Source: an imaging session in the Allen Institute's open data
# Ten motor cortex neurons move one spout, and keep time with the mouse's licking

In this session a thirsty mouse brought a water spout to its mouth with the activity of ten neurons in motor cortex. The ten signals were multiplied together, so any one cell could stop the spout. Over 23 minutes the spout was made half as responsive, and it still arrived on 123 of 125 trials.

That looks like a cortex learning to fire ten cells together, but the cells tell a different story. They became no more synchronous. Their resting activity would have won the early trials, and a rise of about 4% in their baseline brightness is enough to explain the later successes. What the circuit did express was an orderly pattern built around the approaching spout and the start and end of licking. Within that pattern one cell more than doubled its activity during the approach.

## The system and the experiment

Layer 2/3 of motor cortex combines sensory information with signals about coming movements and passes the result to the deeper cells that project out of cortex. A brain-computer interface gives chosen cells in this layer a direct effect on the world. In the published single-neuron version of this task, mice raise the chosen cell's activity within tens of trials, mainly in the last second before reward, while most neighbours change little (Daie and colleagues, 2026, bioRxiv preprint).

Here the cells lay 150 µm deep in the primary motor cortex of a female mouse nearly ten months old. They carried the calcium indicator XCaMP-G and were imaged 58 times a second. The records give neither their cell type nor the mouse's training history. She licked ahead of the water from the first trial, so she probably knew the apparatus.

After a start cue the spout had 10 seconds to travel 7 mm. Its speed followed what I will call the drive: the geometric mean of how far each cell's fluorescence stood above a fixed threshold. All ten cells had equal weight, and if one fell below its threshold the drive was zero. This rule, recovered from the recordings, predicts the spout's average speed across trials with a correlation of 0.92. On arrival a lick released water. The spout withdrew at least three seconds later, once the drive had briefly dipped. Only licks that touched the spout were detected.

A first run with high thresholds produced only 8 arrivals in 34 trials. After a brief test the thresholds were settled at a lower level for the main run of 139 trials. During that run the gain, meaning the spout speed per unit of drive, was halved in eight small steps and then cut sharply for the last 14 trials. Three rest recordings made before the main run total 91 seconds.

Activity is given as percent above a cell's quiet level, the fluorescence it exceeded nine-tenths of the time. "Early" means trials 1–24 of the main run and "late" means trials 102–125. The cells' names are my descriptions of their behaviour. Every measurement comes from this one session.

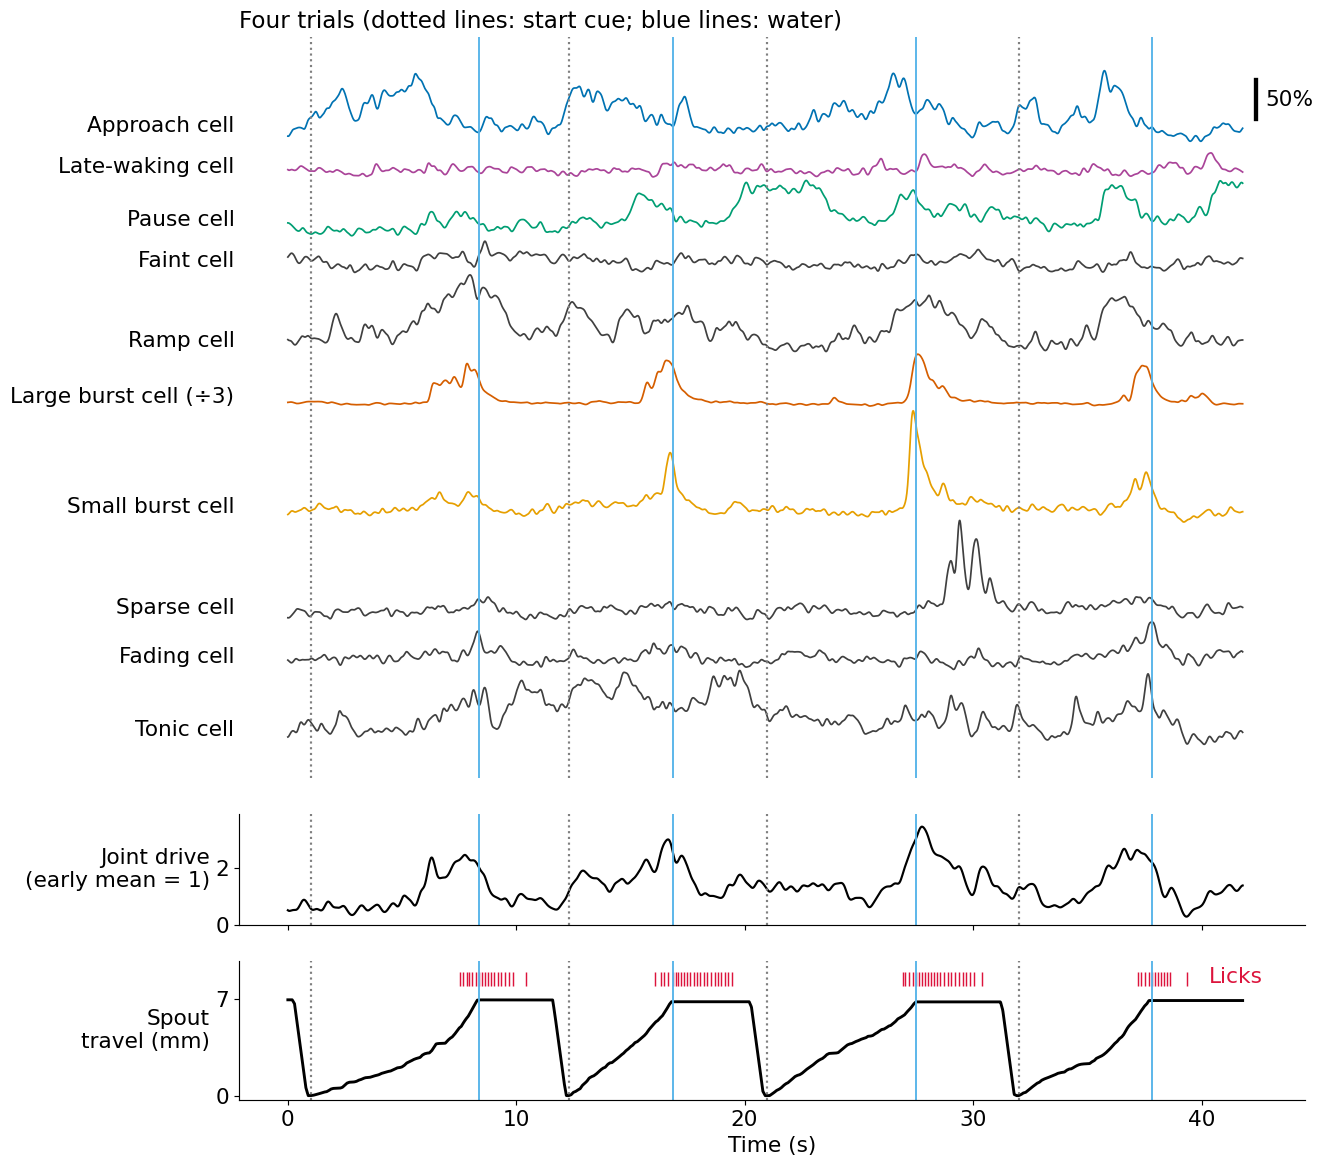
Four consecutive trials show the basic cycle. The spout creeps forward, speeds up as several cells rise, and meets a tongue that is already licking.

## 1. The resting cortex could have won the early trials

Fed through the same rule, the cells' resting activity would have delivered the spout in a median of 5.2 seconds and never missed. The first 13 real trials took 5.1 seconds.

The reason is that the thresholds, apparently set from the last rest recording, sat 6–23% below the cells' quiet levels, so even a quiet cell voted to move. Stops were frequent, with at least one cell below threshold in 44% of early frames, but they were mostly imaging noise. Averaged over half a second, all ten cells were above threshold 98% of the time.

Precise cooperation earned little. Sliding the cells' activity out of step within each trial lowers the drive by only 5%. Removing everything above the median from the most vigorous cell also costs 5%. By contrast, brightening all ten cells by just 1% raises the early drive by 11%. A product of ten terms discounts a large burst in any one and magnifies a small lift in all. The circuit was therefore being paid mainly for its steady level.

## 2. The cells respond to the approach, hardly at all to the cue

No cell rose by more than 1.3 percentage points in the half second after the start cue. Activity built up later, and the drive in the last second before arrival was 1.95 times that in the first two seconds.

Some of this is bound to happen, because a trial starts after a lull and tends to end when the drive is high. But imaginary trials started after random lulls in the same recording give a ratio of only 1.38 (95% range 1.25–1.51). On held-out trials, time since the cue explained 13% of the variation in drive, the spout's position 31%, and time relative to the first lick 39%. For the most vigorous cell the figures were 11%, 34% and 42%. For two cells that rose slowly, position and time since the cue did about equally well.

The likely mechanism is a loop that runs through the animal. Ongoing activity moves the spout, the nearing spout prompts the mouse to prepare and start licking, and that activity pulls the spout in faster. Frontal cortex is known to ramp up before timed movements (Yang and colleagues, 2025, Nature), so such a ramp need not have been learned for the interface. Because the spout's position is itself the running sum of the drive, this session cannot fully separate cause from effect.

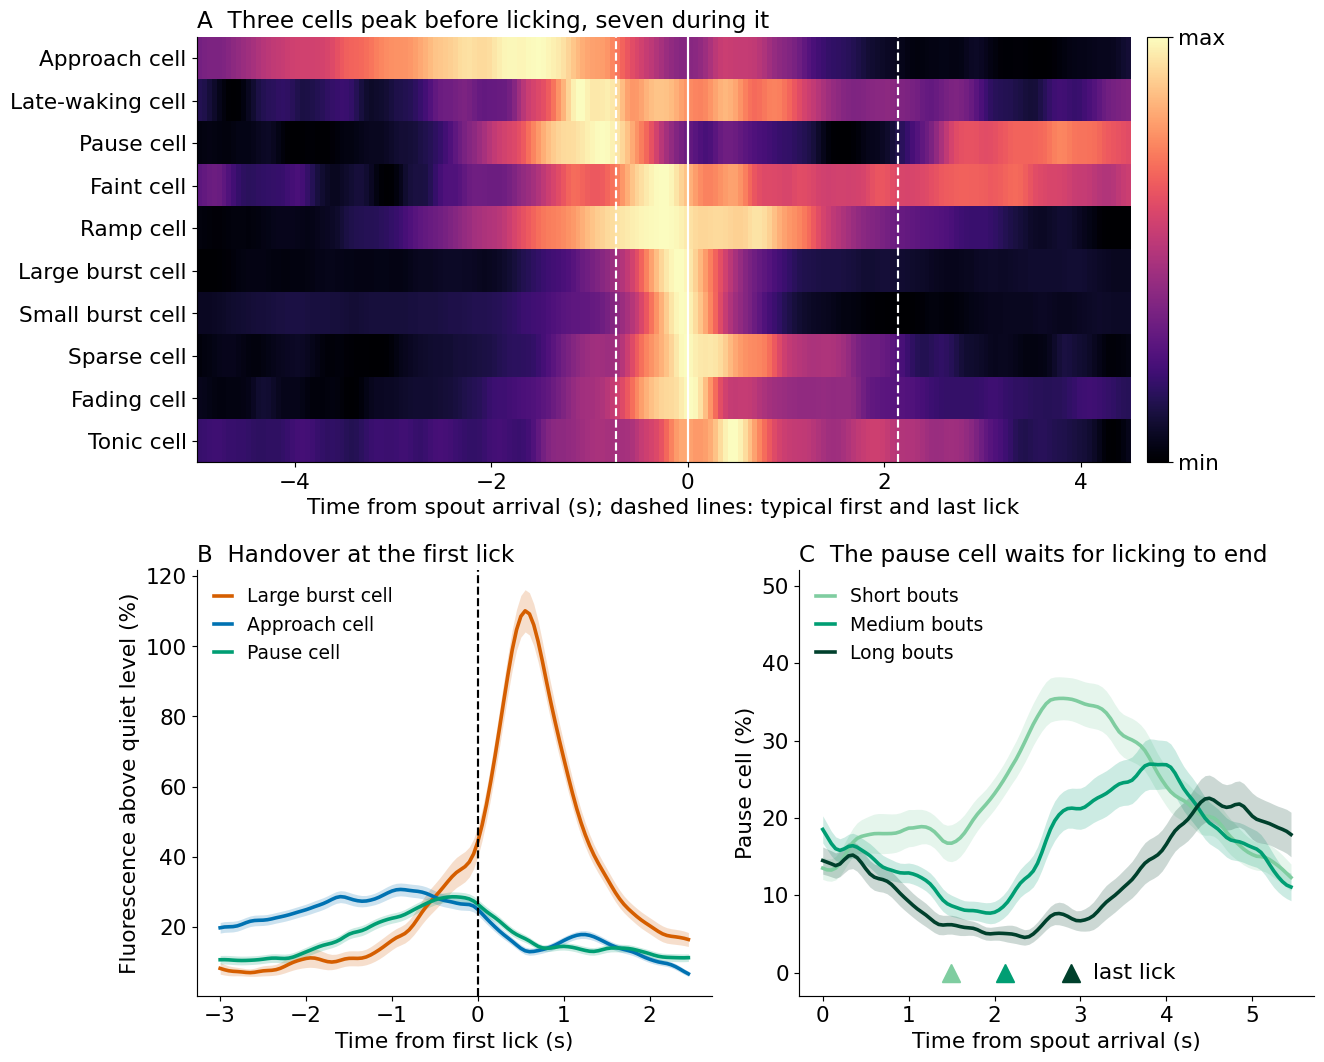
## 3. The first lick marks a handover between cells

All ten cells were tied to the trial cycle more strongly than in any of 500 time-shifted comparisons, but they played different parts (panel A). Across 122 rewarded trials before the final cut, the first lick came a median of 0.73 seconds before arrival, with the spout 1.5 mm short.

The approach cell led. It was above half its peak from about 3.6 to 0.6 seconds before arrival. The pause cell peaked at 0.9 seconds before arrival, and the ramp cell rose broadly over the last two seconds. Six cells, including the ramp cell, peaked within the final 0.3 seconds. The tonic cell peaked about 0.45 seconds after arrival. The late-waking cell barely took part: the trial cycle explained 4% of its fluctuations, against 47% for the ramp cell.

At the first lick the leaders gave way (panel B). The approach cell dropped by 15 points and the pause cell by 10, each falling on about four trials in five. At the same moment two burst cells, already stirring, took off. The large burst cell reached a median peak of 153% and passed 50% on 88% of trials, compared with 11% in an equally long window after the cue. Whether licking began early or late, its average rise was half complete 0.1–0.2 seconds after the first contact.

This cell does not simply report tongue movement. Between 1 and 1.5 seconds after arrival it had fallen to 18%, while the mouse was still licking six times a second. It usually marks the opening of the bout, when the tongue is reaching for a spout that is still dry, although one large burst in seven came over a second from any lick. My guess is that it belongs to a group that shapes those first reaches and suppresses the preparatory cells through local inhibition.

Licking shifted the brain by 2–3 µm, but motion, sampled once a second, added no more than about 3 percentage points to the variance explained by the trial cycle in any cell. The bursts also ended while the brain was still displaced. Glow from surrounding tissue, which was not subtracted, cannot by itself make some cells rise as others fall. The smaller peaks of the faint, sparse, fading and tonic cells are less secure and could contain either artefact.

## 4. One cell brackets the lick bout

The pause cell was the most unusual of the ten. It was active just before licking, subdued during it, and active again afterwards. It rose from 10% in the last second of a bout to 23% about a second after the bout, and it rose on 77% of trials.

Its return kept time with the mouse's own behaviour (panel C). When bouts ended on average 1.5, 2.1 and 2.9 seconds after arrival, the cell was halfway back at about 2.2, 2.7 and 3.8 seconds. The spout withdrew at a median of 3.4–3.6 seconds in all three groups, so its withdrawal cannot explain this. Nor does the cell respond merely to a still tongue or a still brain. Early in the trial, with no licking, it sat at only 12%.

Its two active periods share a spout that is close by and not being licked, but the cell also averaged 21% at rest, with the spout out of reach. It might signal holding back, or whisking. Both are guesses. Cerebellar Purkinje cells also change their firing around both ends of a lick bout (Gaffield and colleagues, 2022, eLife), so marking these boundaries is not unique to cortex.

## 5. Two pairs were already coupled, and the ten never became one team

Over the whole run the average correlation between two cells was 0.16, and only 0.06 once their shared timing within the trial was removed. Two of the 45 pairs stood out: the approach and ramp cells at 0.43, and the two burst cells at 0.41. Both pairs were already coupled at rest, at 0.60 and 0.37, as were a few others. Their frame-to-frame noise was nearly independent, so the partners do not simply overlap in the image.

More than a hundred rewards did not tighten the group. The average correlation during the approach was 0.22 in early trials and 0.22 in late ones. The pairings probably reflect shared inputs or connections that predate the session, which the task recruited as they were. With synchrony worth only 5% of the drive, there was little incentive to change them.

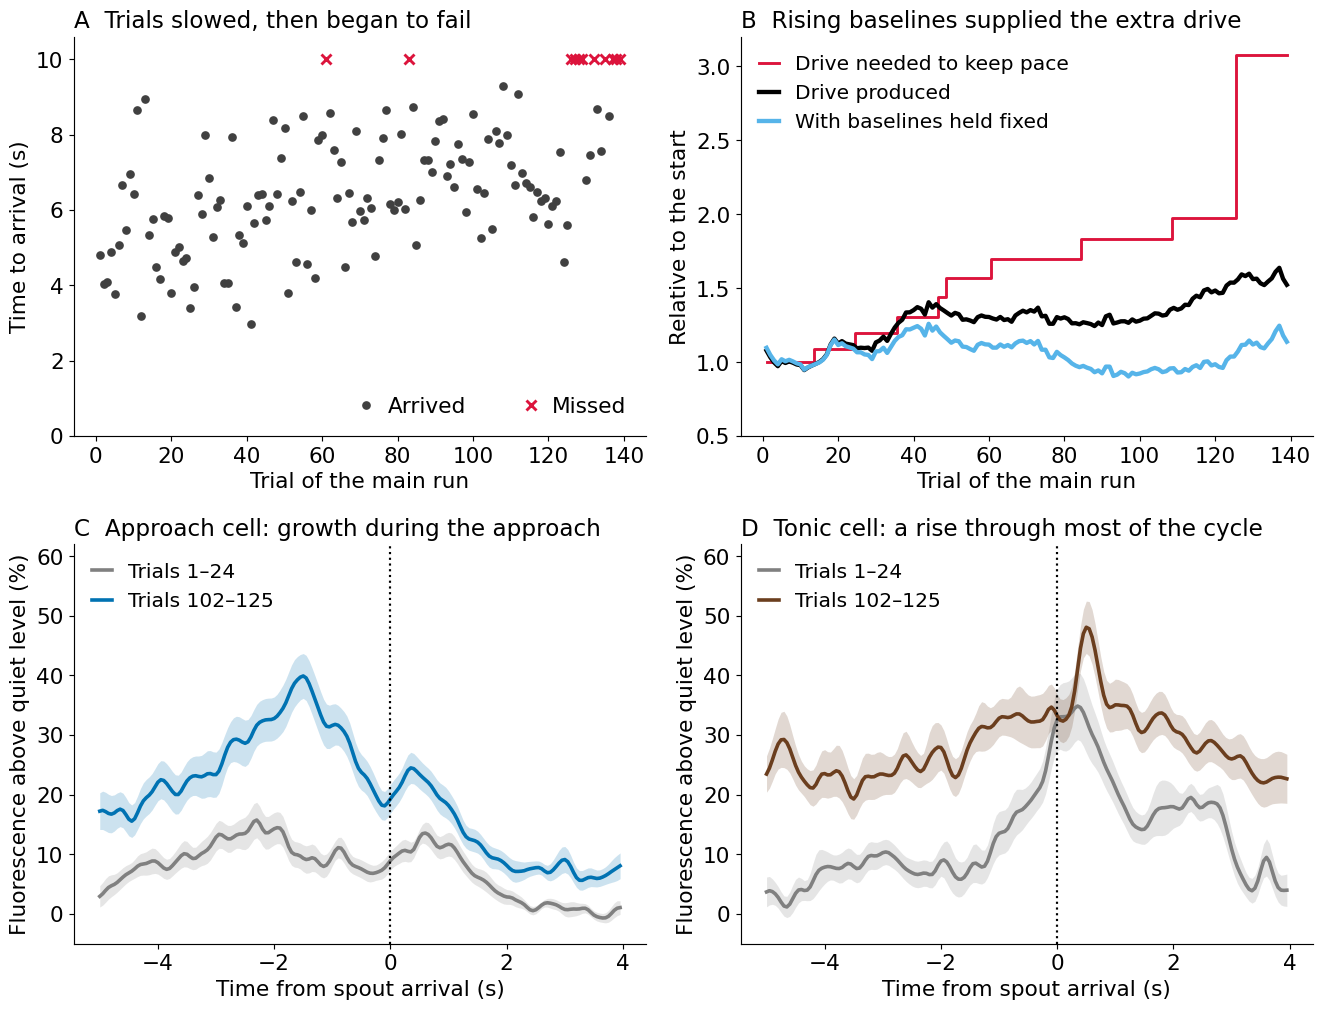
## 6. Rising baselines supplied the extra drive

As the gain was halved, the median time to arrival lengthened from 4.9 to 6.5 seconds (panel A). The cells made up part of the loss, producing 41% more drive in late trials than in early ones (panel B). This mattered. At the halved gain, early activity would have succeeded on about 58% of trials, whereas the mouse succeeded on all 17.

The increase was not aimed at the moments when it was useful. Drive rose by a similar 43% in the two seconds after arrival, when it moved nothing. The large burst cell peaked about a fifth higher, but averaged 83% in the last second of early trials and 76% in late ones.

Instead, the baseline fluorescence of nine of the ten cells crept up, with a median change across the ten of 4%. When each baseline is held at its early value, late drive is about 0.95 of early drive, and the improvement is gone. Before the final cut, only a passing excess of about 10%, around trials 36–60, survives.

The source of that creep is unresolved. It could be more sustained firing, a change of arousal that brightens the surrounding tissue, or optical drift, since the image slid about 2 µm sideways over the run. It was not uniform. The tonic cell's baseline rose 13%, and its average during trials went from 10% to 26%, with a similar rise through most of the cycle (panel D). The fading cell's baseline fell 5%. Such differences could reflect firing, but drift can also brighten one cell and dim another. A uniform brightening of 3.5% would reproduce the whole improvement, so the success rate is not evidence of learning.

## 7. The approach cell changed in a way that drift cannot explain

Between three seconds and one second before arrival, the approach cell averaged 12% in early trials and 33% in late ones (panel C). Measured against its own level about three seconds after the same arrival, which cancels a drifting baseline, its response grew from 11 to 26 points (p = 0.0002). No other cell showed a reliable increase by this measure. Most of the change appeared around trial 30, about five minutes into the run, when the image had barely begun to slide.

Longer waits do not account for it. Among trials of similar length the cell still doubled, from 16% to 32%. In the slow, mostly failed trials of the first run it averaged 13% over the whole trial, against 22% in late trials.

This is the session's best candidate for learning. The cell is active while the spout is moving and shortly before reward, a good position for reinforcement to strengthen its inputs. Daie and colleagues found that learning altered local connections especially among cells with preparatory activity, although theirs were active before the trial began.

Several things limit that reading. The cell averaged 26% during one rest recording, so it may have been redeploying activity it already had. Baseline aside, its growth added only about 3% to the drive. The cells that most often stopped the spout early on were not reliably the ones that grew (rank correlation 0.26, p = 0.47). And with no unrewarded neighbours recorded, a change in how the mouse anticipated the spout would look the same.

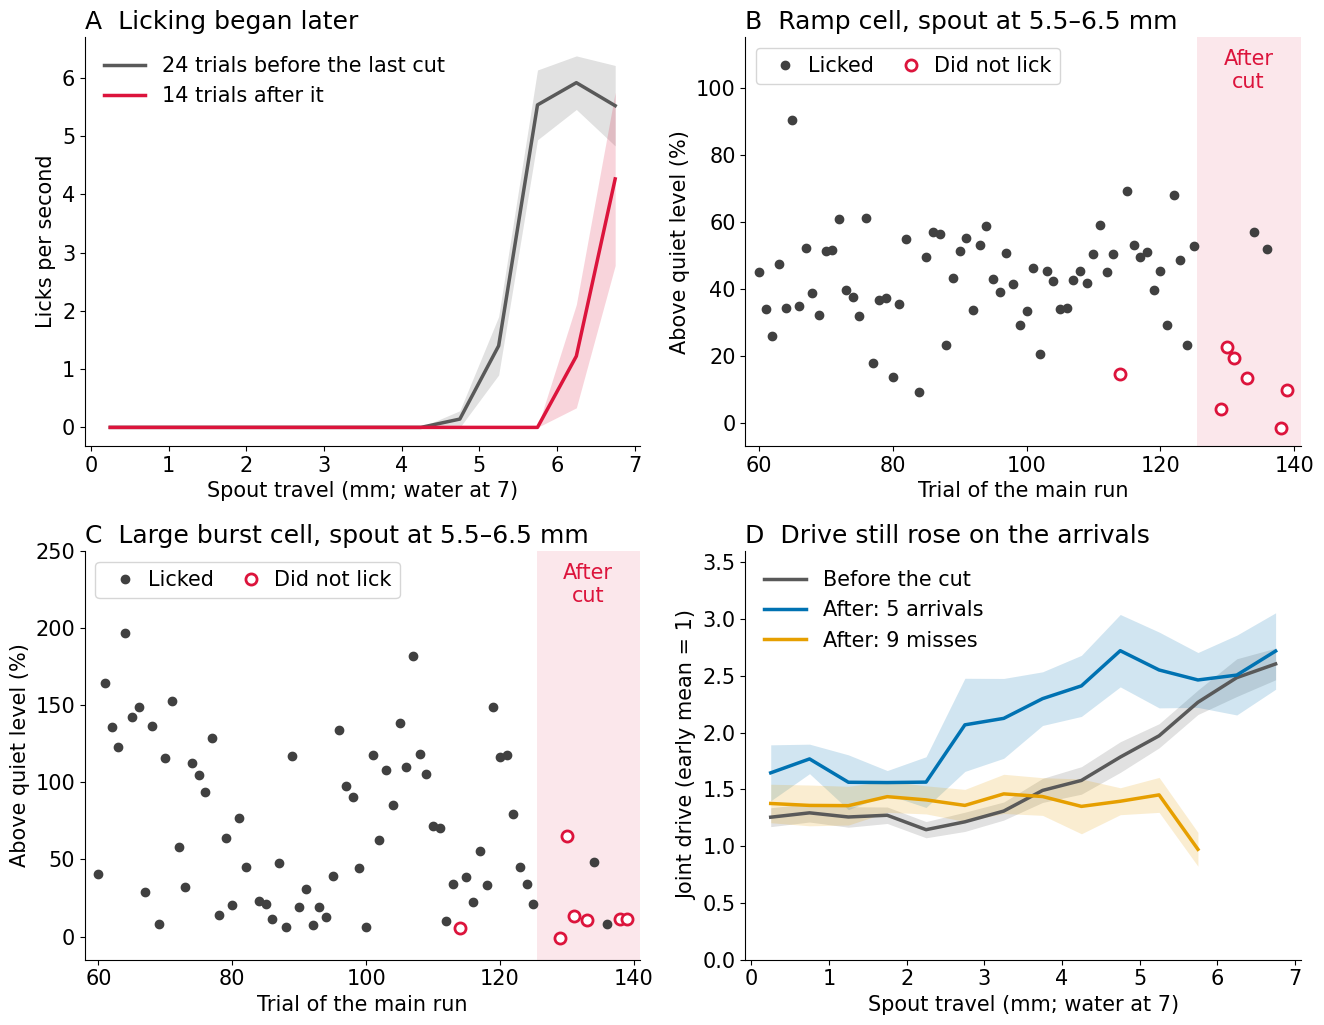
## 8. When the spout slowed sharply, early licking lapsed and the ramp cell went with it

The last cut lowered the gain by a further 36%, and only 5 of 14 trials succeeded. That is about what unchanged activity predicts, and the average drive did not change detectably. The pattern underneath it did.

With the spout between 5.5 and 6.5 mm along its path, the mouse had licked on 23 of the 24 preceding trials. Now she licked on 2 of the 8 trials that got well into that stretch (panel A). There the ramp cell fell from 43% to 21%, averaging 54% on the two trials with licks and 11% on the other six (panel B). It seems to need a mouse that is about to act, as well as a nearby spout. The large burst cell fell from 74% to 20%, but it waxed and waned anyway (panel C). It had sunk to 30% in trials 85–95, when she licked every time, and was fading again before the cut.

Other cells went the opposite way. The approach cell started trials already active, at 26% over the first 2 mm compared with 14% before. The late-waking cell, which had averaged 2.5 large calcium events a minute and reached about 6 just before the cut, now produced 9.0, close to its resting rate of 8.5. With these two and the tonic cell more active, the five successes ended with as much drive as before, whereas the misses showed no surge (panel D). Across the ten cells, the shift resembled the difference between rest and early task performance (correlation 0.88), but some earlier stretches did nearly as well (up to 0.84).

My guess is that the mouse, less thirsty after more than 130 rewards, stopped anticipating a slow spout. She still collected all five rewards. Failure alone had not deterred her in the first run, when she licked on all nine trials that reached the same stretch. The image also moved by 1–2 µm just after the cut, so a change of posture could contribute.

## What this circuit appears to do

These ten neurons behave like a small sample of a circuit for meeting an approaching object with the tongue. Some are active while the mouse waits, some fire as licking begins, and one marks the edges of the bout. The interface drew its steady motion from their ongoing activity and its final acceleration from that pattern. When anticipatory licking lapsed, other cells carried the few remaining successes. Whether the mouse ever controlled the ten cells as a group is doubtful, and the clearest sign of adaptation lies in a single cell that became more active while the spout was on its way.

